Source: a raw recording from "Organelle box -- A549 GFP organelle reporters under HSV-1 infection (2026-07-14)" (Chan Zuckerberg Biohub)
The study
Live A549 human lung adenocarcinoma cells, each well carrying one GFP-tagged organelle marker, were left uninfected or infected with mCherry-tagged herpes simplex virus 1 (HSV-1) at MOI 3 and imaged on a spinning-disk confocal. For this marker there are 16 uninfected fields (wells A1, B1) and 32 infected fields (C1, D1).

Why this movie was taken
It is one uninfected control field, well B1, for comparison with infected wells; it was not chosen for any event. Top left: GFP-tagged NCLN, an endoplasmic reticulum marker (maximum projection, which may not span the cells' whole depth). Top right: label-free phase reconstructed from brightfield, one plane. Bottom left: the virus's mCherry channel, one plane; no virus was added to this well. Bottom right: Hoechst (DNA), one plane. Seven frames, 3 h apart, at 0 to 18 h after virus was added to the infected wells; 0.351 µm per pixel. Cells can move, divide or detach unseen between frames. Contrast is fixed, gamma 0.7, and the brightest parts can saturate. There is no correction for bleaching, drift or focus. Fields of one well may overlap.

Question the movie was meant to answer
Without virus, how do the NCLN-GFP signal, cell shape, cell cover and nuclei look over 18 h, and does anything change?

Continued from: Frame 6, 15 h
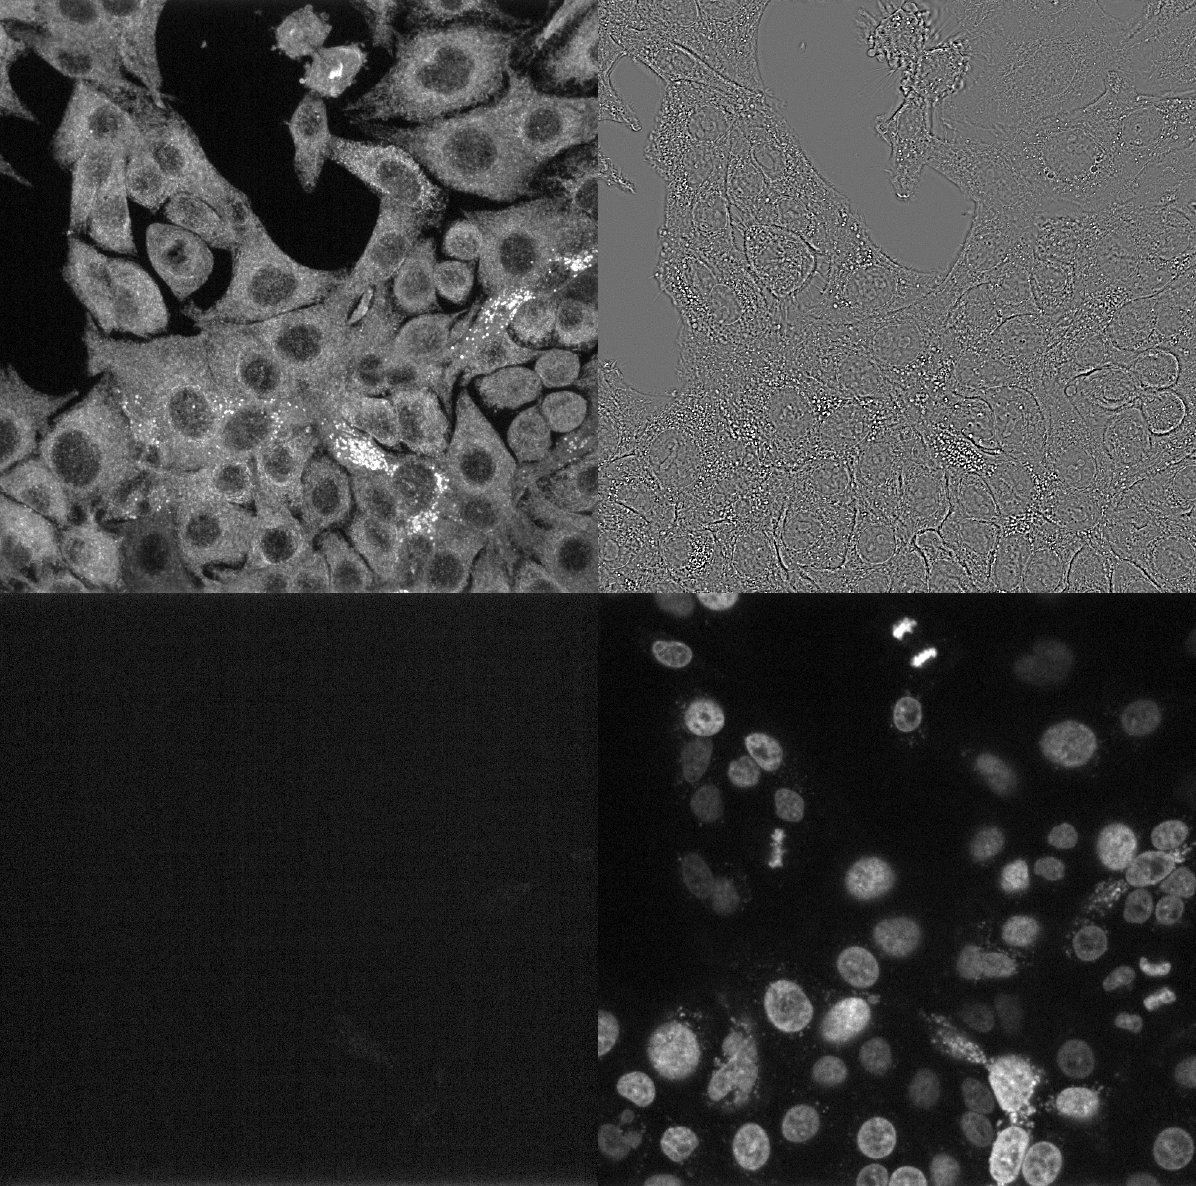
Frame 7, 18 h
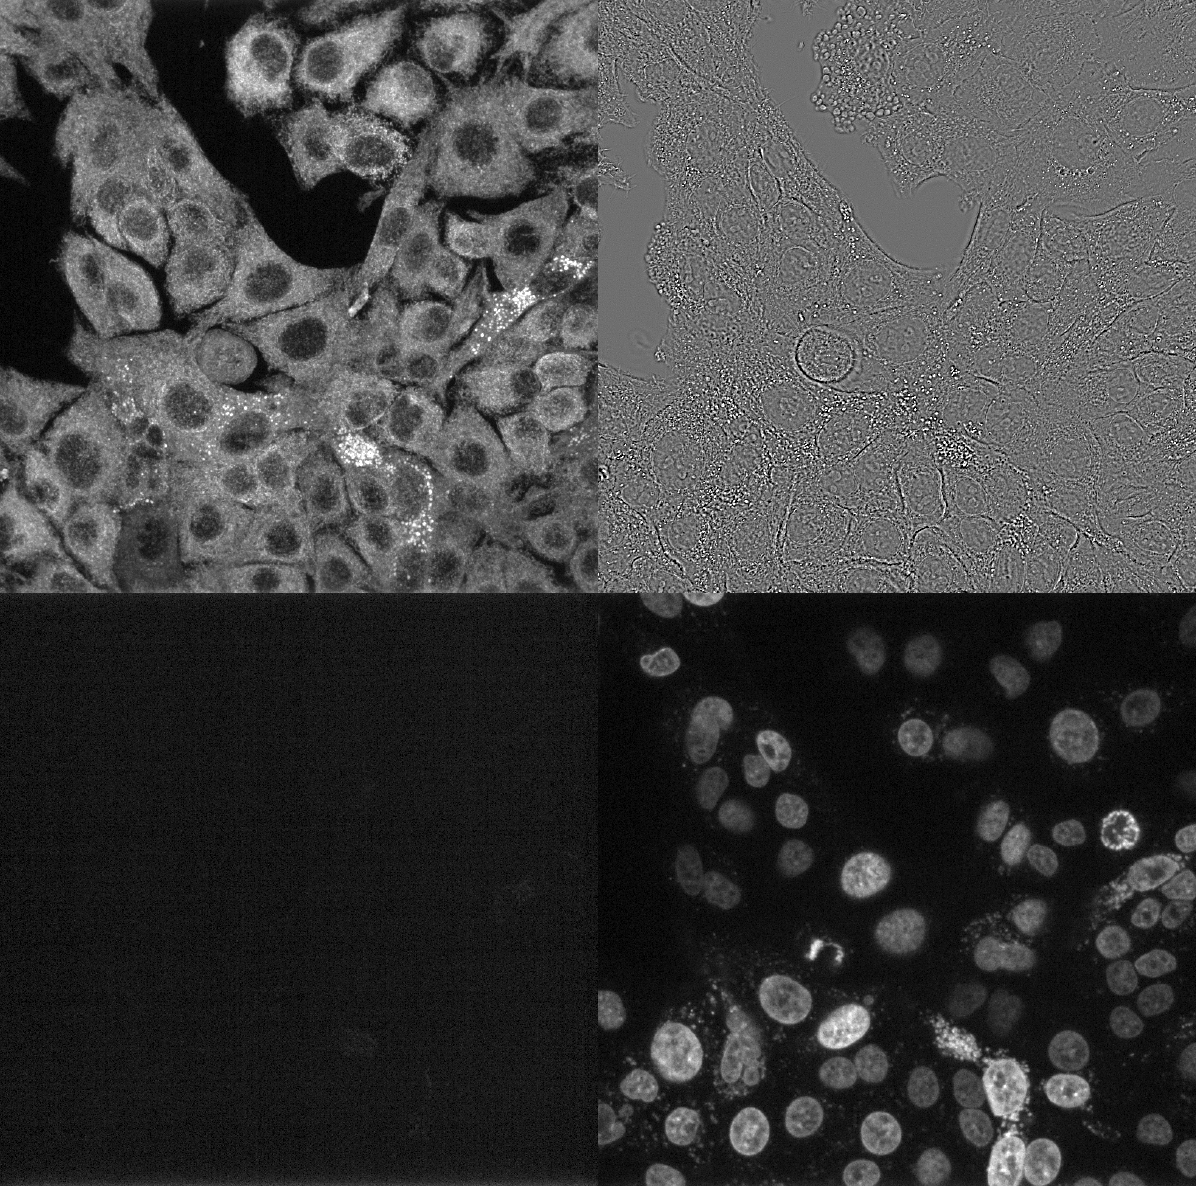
Division keeps adding cells, and the mitoses seen at 15 h have all produced paired interphase nuclei. The large cell in the open gap is now two cells with NCLN-GFP around both nuclei, so the polar streaks gave way to ordinary ER. One daughter lies flat; the other is more compact, and its surface carries many ring-like bodies in phase, probably blebs persisting as it respreads, though stress is possible. The island's metaphase plate has become two nuclei, and the separating pair at the sheet's right has rounded into interphase nuclei. Nearby, the spread cell with the kidney-shaped nucleus has most likely divided unseen: two compact cells replace it, each with a nucleus about half as large.

Two more cells have entered mitosis. Near the sheet's center, one has rounded up around a curved, condensed chromosome mass without a clear nuclear void, fitting prometaphase after envelope breakdown. Near the right edge, another is probably in prophase: chromatin has condensed into clumps around the nuclear rim, while NCLN-GFP is still mostly excluded and the cell remains spread.

Over 18 h, this virus-free well shows a sheet that spreads, divides and partly fills its gaps, with no obvious death. Interphase ER remains broadly distributed, granules persist, and mCherry stays essentially blank.

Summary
These A549 cells behave as a growing epithelial sheet: they spread and migrate into open substrate, round up to divide, then flatten again. At 0 h a sheet, an island and scattered cells surround wide gaps, and a closely pressed pair already suggests recent division. By 6 h the cells are flatter and better connected, and the isolated round cell has begun to spread. Clear mitosis first appears at 9 h. At 15 h cells are caught from metaphase to late anaphase or telophase, and their daughters have interphase nuclei by 18 h, when two more cells are in early mitosis. Nuclei in view rise from about 50 to 70-75, mainly through division, though some may have migrated in. Cells cover roughly two-thirds of the field at 0 h and nearly nine-tenths at 18 h.

NCLN-GFP marks ER throughout interphase cytoplasm. The nuclear void disappears when the envelope opens in mitosis, ER gathers at the pole side of the separating chromosomes in one dividing cell, and the daughters regain the void, showing that ER membrane is again excluded from nuclei. The gaps shrink but remain open at 18 h.

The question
This field answers the question clearly at the scale of whole cells, but only partly for fine ER structure. Without virus, cells spread (most by 6 h), cover more substrate and divide (clearly from 9 to 18 h). Interphase nuclei stay mostly smooth and oval, but a few are lobed, so nuclear lobing alone does not indicate infection. NCLN-GFP remains broadly cytoplasmic. Its nuclear voids sharpen by 6 h, probably because cells flatten. Mitotic rounding, ER redistribution and the rim-condensed chromatin of prophase are normal changes that could be mistaken for infection; HSV-1 also pushes chromatin to the nuclear rim (PMC5378911). mCherry stays blank except for faint granules. The 3 h dimming, shared with Hoechst and reversed by 6 h, limits intensity comparisons; another field of this well shows it too, while one from the other uninfected well does not, so it is local to this well or its imaging. One field, unresolved tubules and 3 h intervals cannot establish the control range or exclude brief events or detached cells.

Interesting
1. Two island nuclei, compact and bright at 0 h, taper toward each other and share a Hoechst thread at 6 and 9 h; it is gone at 12 h. They may be daughters of a division before the movie, joined by a chromatin bridge. Confidence is moderate. Faster 3D imaging with labelled histone and lamina, then staining for BAF and γH2AX, would test this.

2. The granular cell at the sheet's lower left keeps an irregular, apparently lobed nucleus, with several separate GFP-poor areas from 3 h onward, and does not visibly divide. It could be polyploid or senescent with autofluorescent lysosomes; overlapping cells could mimic lobes. By contrast, the cell with the kidney-shaped nucleus near the upper gap apparently divides between 15 and 18 h, so an indented nucleus need not mean arrest. Confidence is low to moderate. Untagged, unstained controls, spectral imaging, LAMP1, lamin and β-galactosidase staining would help.

3. Phase shows small ring-like bodies along the island's outer edge from 0 h, so they are not a late change. Blebs stud the dividing cell in the upper gap at 15 h, and similar bodies cover one of its daughters at 18 h. An infected-well field shows them around a paired cell at 0 h as well, before infection could plausibly cause them. They are probably membrane blebs of dividing or respreading cells, but vacuoles or early stress remain possible, so "no obvious death" needs later frames. Confidence is high that they appear, low on cause. Membrane dye, a fluid-phase tracer and annexin V with minute-scale imaging would separate these.

